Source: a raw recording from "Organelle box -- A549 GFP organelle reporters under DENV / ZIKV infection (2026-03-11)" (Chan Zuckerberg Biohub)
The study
Live human lung adenocarcinoma A549 cells, each well carrying one GFP-tagged organelle marker, were imaged in 3D every 6 h on a spinning-disk confocal, either uninfected (two wells) or after adding dengue or Zika virus.

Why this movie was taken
It is one of 9 fields of the Zika well D6 for this marker, part of a systematic collection and not chosen for what it shows. Uninfected (A6, B6) and dengue (C6) fields share its layout and fixed contrast. Left panel: GFP-tagged GOLGA2, a Golgi apparatus marker, as a maximum projection that may not span the full cell depth, shown with gamma 0.7; the brightest parts can saturate. Right panel: the same field in label-free phase, one plane. 0.353 µm per pixel, each panel about 211 µm wide. Only 4 frames, at 0, 6, 12 and 18 h after the first; filming began a few hours after virus was added, dose not given. No channel shows which cells are infected. Cells can move, divide or detach unseen between frames. Bleaching, drift and focus are not corrected. Fields of one well may overlap and are not independent replicates.

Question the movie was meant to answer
Do the distribution and brightness of the Golgi marker, and the cells' shape and number, change over 18 h in the Zika-virus well, and how does this compare with uninfected and dengue fields?

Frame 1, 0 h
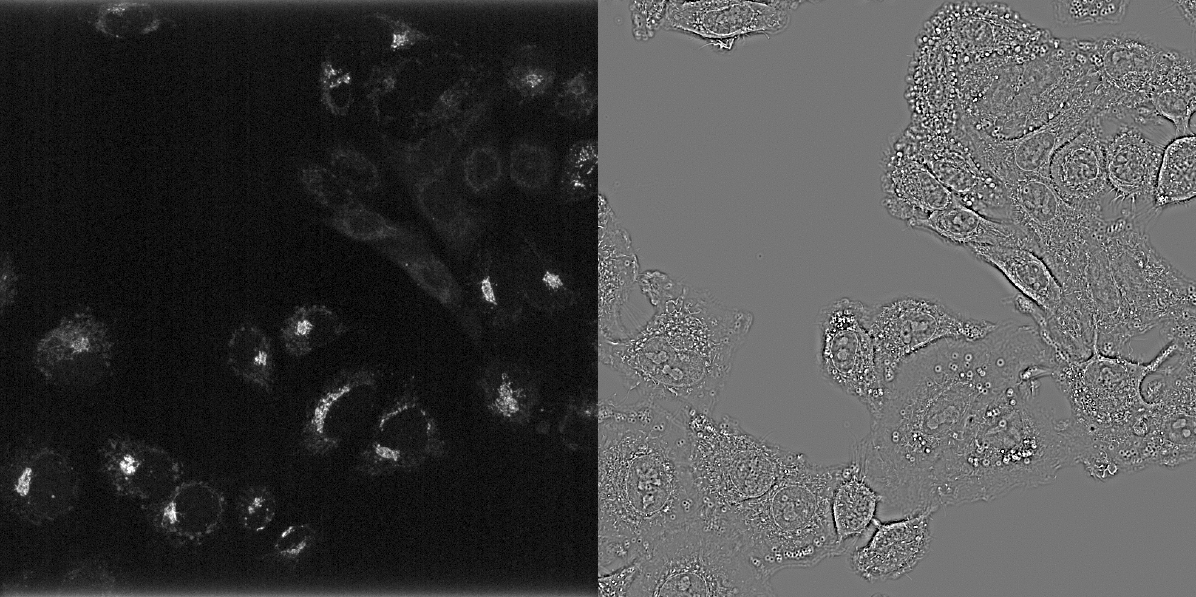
These A549 lung epithelial cells carry GFP-tagged GOLGA2 (GM130), a matrix protein on the cis face of the Golgi, where cargo arrives from the ER. In interphase, microtubules and dynein normally gather Golgi stacks near the centrosome and tethers link them into a ribbon beside the nucleus. Zika virus tests this system because, as other work shows, it replicates on remodelled ER membranes, buds into the ER and matures through the Golgi, which can fragment during infection.

At this first time point, already a few hours after virus was added, many cells still hold GOLGA2 in one compact juxtanuclear patch. Others have looser Golgi: in the large, thinly spread cell or cells near the centre, it curves along two nuclei in arcs and separate pieces, which could reflect cell size or more than one nucleus as readily as infection. Several cells in the upper island, including elongated ones at its edge, show only faint, diffuse signal and no clear ribbon, probably through low tag expression, mislocalised protein or Golgi outside the projected depth.

The cells are mostly flat and attached, in islands bordering open substrate, with granules or vacuoles in many and no obvious widespread rounding. This mixed state is the baseline; infected cells cannot be identified.

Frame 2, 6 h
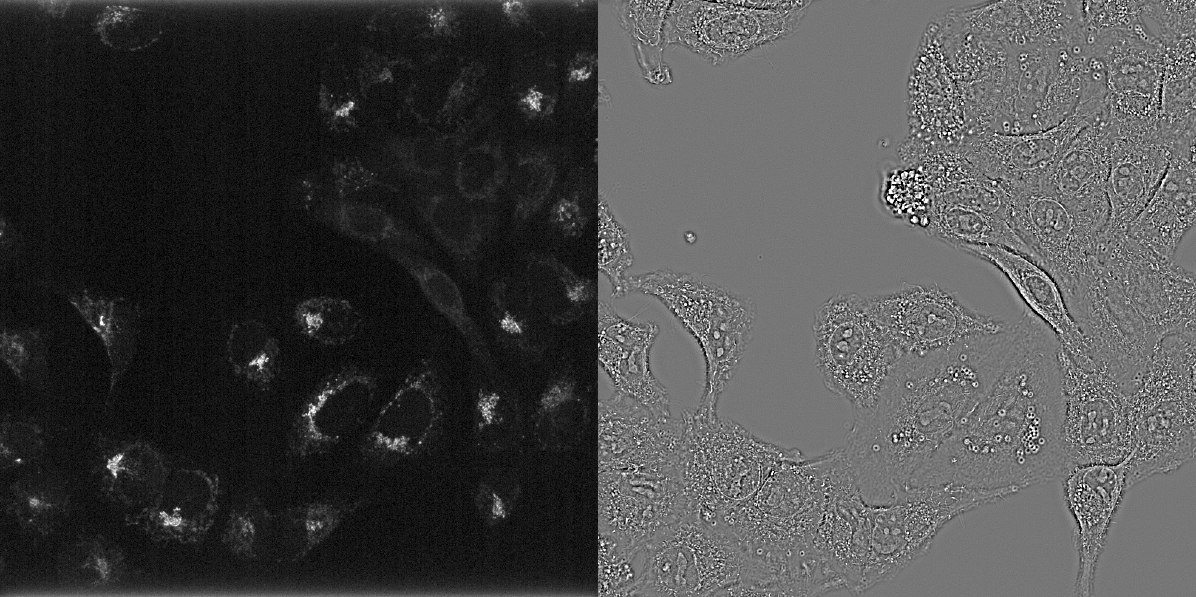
Most cells keep their Golgi assembled while they crawl and spread, so there is no field-wide collapse of the ribbon by 6 h. GOLGA2 still forms juxtanuclear patches in many cells, and the arcs along the two nuclei of the large spread cell or cells persist. That stability fits cell geometry better than progressive fragmentation, though it does not exclude infection.

The faint cells of the upper island, including the elongated one, still show diffuse, partly perinuclear signal without a ribbon. A passing state such as mitosis is therefore unlikely; stably low or mislocalised tag is more plausible.

Two small neighbouring cells at the lower edge have apparently flattened and extended, with looser Golgi patches, perhaps daughters respreading after division. A tapered cell now reaches into open substrate below the right-hand island.

At the upper island's free edge, one cell has contracted into a rounded, vesicle-filled mass with only a few GOLGA2 puncta nearby. It is probably dying, but whether from Zika or ordinary turnover is unknown.

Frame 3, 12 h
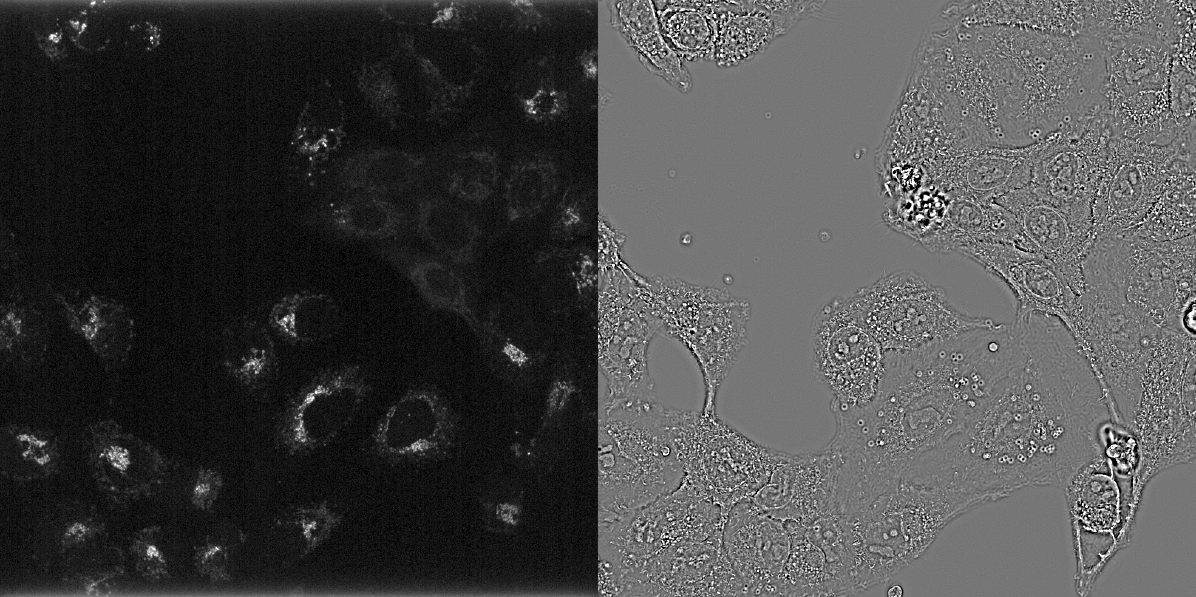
Golgi organisation is loosening in a minority of cells while most ribbons stay beside their nuclei. The clearest case is the granular cell at the upper island's free edge: its compact GOLGA2 patch has broken into beads and scattered pieces, and the share of signal within about 3 µm of its densest point has roughly halved. The left-hand cell, which has spread but still keeps a thin trailing process anchored to the lower island, shows a smaller change, from an already loose streak to a looser cluster. In the adjoining central pair one Golgi opens slightly and the other barely changes. Around the right nucleus of the large central pair, thin arcs and fragments now nearly close into a ring, as the two nuclei move apart (about 30 µm, from 24 µm). Movement, respreading or early infection could each do this, and focus may contribute. The upper island's faint cells remain diffuse even as the elongated one broadens.

Cell damage is clearer but local. Where one vesicle-filled mass stood at the upper island's edge there are now two, and the nucleus of the granular cell beside it can no longer be found, so a second cell has probably died. Beside the tapered cell below the right-hand island, a neighbour has apparently contracted into a refractile, blebbed body with only weak GOLGA2 puncta, and another refractile body has appeared at the right edge of the field.

At the upper left, three compact cells occupy what looked like two, suggesting division or immigration. Nothing here marks which cells are infected.

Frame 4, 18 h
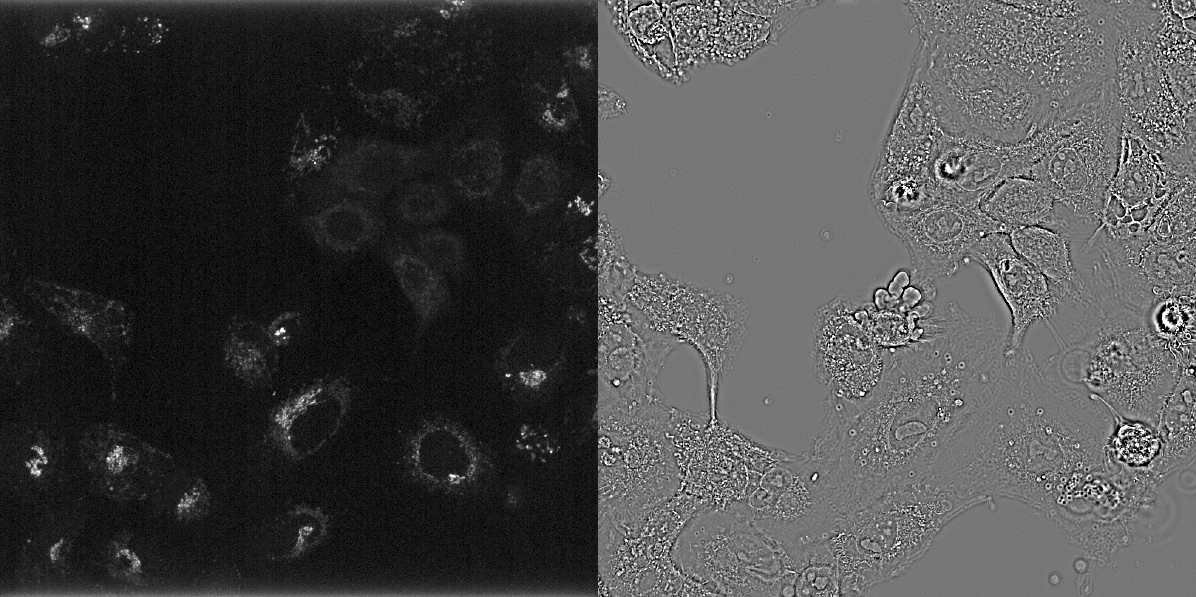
Golgi dispersal and cell damage have both advanced, but only in some cells. In the left-hand spread cell the loose GOLGA2 cluster has thinned into small pieces spread over about 10 µm rather than 6 µm, although the cell remains attached, so detachment is not the cause. The right nucleus of the large central pair keeps its ring of fragments, now with one small bright clump, while the left nucleus keeps its arc. The nuclei now lie about 46 µm apart, favouring two cells. A large cell in an uninfected field keeps a similar ring of fragments throughout, so this layout alone need not mean infection or progressive unlinking.

One of the adjoining central cells has contracted and thrown out large blebs, its GOLGA2 condensed into bright spots, which is probably apoptosis; its attached neighbour's Golgi has meanwhile dispersed into a fainter cluster. Below the right-hand island the tapered cell and its compact GOLGA2 patch are gone. Granular remains with almost no GOLGA2 lie there, beside a rounded granular cell holding dispersed puncta, and six-hour gaps leave unclear which came from which cell. The refractile body at the right edge persists.

Many cells still keep juxtanuclear Golgi. Among the upper island's faint cells, which stay diffuse, two compact cells now sit side by side where one spread cell lay, probably after a division, so some cells still appear to proliferate. The damage is visible, but its cause is not marked in this field.

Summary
GOLGA2 marks the cis-Golgi, whose stacks motors normally gather beside the nucleus and tethers join into a ribbon. Zika virus, in other work, matures through this organelle, so its layout could reveal stress.

At 0 h many cells held compact juxtanuclear Golgi, while two large central nuclei were flanked by arcs and some upper-island cells showed only faint, diffuse signal. By 6 h most Golgi had stayed assembled as the cells moved, but one edge cell had become a vesicle-filled mass. By 12 h several ribbons had loosened, most clearly in the granular upper edge cell; fragments nearly ringed the right central nucleus, a second edge cell had probably died, and refractile bodies had appeared on the right. By 18 h the left-hand cell's Golgi was scattered pieces, one adjoining central cell was blebbing with condensed GOLGA2, its neighbour's Golgi had dispersed, and the tapered cell had been lost or had rounded up. Many cells still kept juxtanuclear Golgi and remained attached. Change was gradual and uneven, with no field-wide collapse.

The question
Within this field GOLGA2 becomes more dispersed in a minority of cells, modestly at 12 h and clearly at 18 h. The share of bright GOLGA2 area in pieces larger than about 10 µm² fell from 0.83 at 0 h to 0.65 at 18 h. It also fell in another Zika field (0.85 to 0.61) and two dengue fields (0.95 to 0.80; 0.90 to 0.84), but not in two uninfected fields (0.88 to 0.97; 0.84 to 0.84). The contrast depends on the brightness cutoff and is weak when dim signal is included. Total GOLGA2 signal fell about a fifth here, but changes elsewhere ranged from a 14% loss to a 21% gain, so no Zika-specific dimming can be claimed with bleaching and focus uncorrected and bright parts saturating.

Several cells here round up or bleb by 18 h. Similar refractile bodies appear in the other Zika field and both dengue fields, whereas the uninfected fields show little beyond debris and granules. Cells covered about 58% of this field at 0 h and 66% at 12 and 18 h, while uninfected cover kept growing (47 to 69%; 70 to 90%); a reliable cell count is not possible. Dispersal and death therefore fit flavivirus infection but do not separate Zika from dengue, and with one Zika well, few fields and no infection marker the cause is not proven. In other work, GM130 becomes diffuse in Zika- and dengue-infected Vero and BHK-21 cells at 48 h (PMC8648732), and Zika-infected A549 cells start rounding at about 24 h (PMC9431523).

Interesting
1. Golgi dispersal and death may be separable. The left-hand cell and the blebbing cell's neighbour scattered their GOLGA2 yet stayed attached, while the blebbing cell condensed its own. Dispersal could be an infection response, a migration state or an early death step. Confidence is moderate for the contrast, low for cause. Frequent imaging with a caspase reporter, then viral envelope staining of the same cells, would test it.

2. Most of the faint upper-island cells lack a ribbon at all four times, and two compact faint cells at 18 h probably come from a division. Faint cells also occur in uninfected and dengue fields, so they are not specific to Zika. They may be a clone with low or mislocalised tag, the diffuse signal perhaps partly autofluorescence. I am fairly confident of the persistence, not of clonality. Staining endogenous GM130 and another Golgi protein, alongside untagged cells, would separate lost tag from absent ribbon.

3. Death at the upper edge may have passed between neighbours. Two granular cells lay side by side at 0 h; one was a mass at 6 h, and by 12 h there were two masses and the second nucleus was gone. By 18 h two refractile bodies lie among or over attached cells. Local spread of infection, shared stress or chance could explain the pairing, and neighbours may be engulfing the remains. Confidence is moderate for two deaths, low for the link. Viral staining with a membrane label and a pH-sensitive corpse dye would distinguish these.

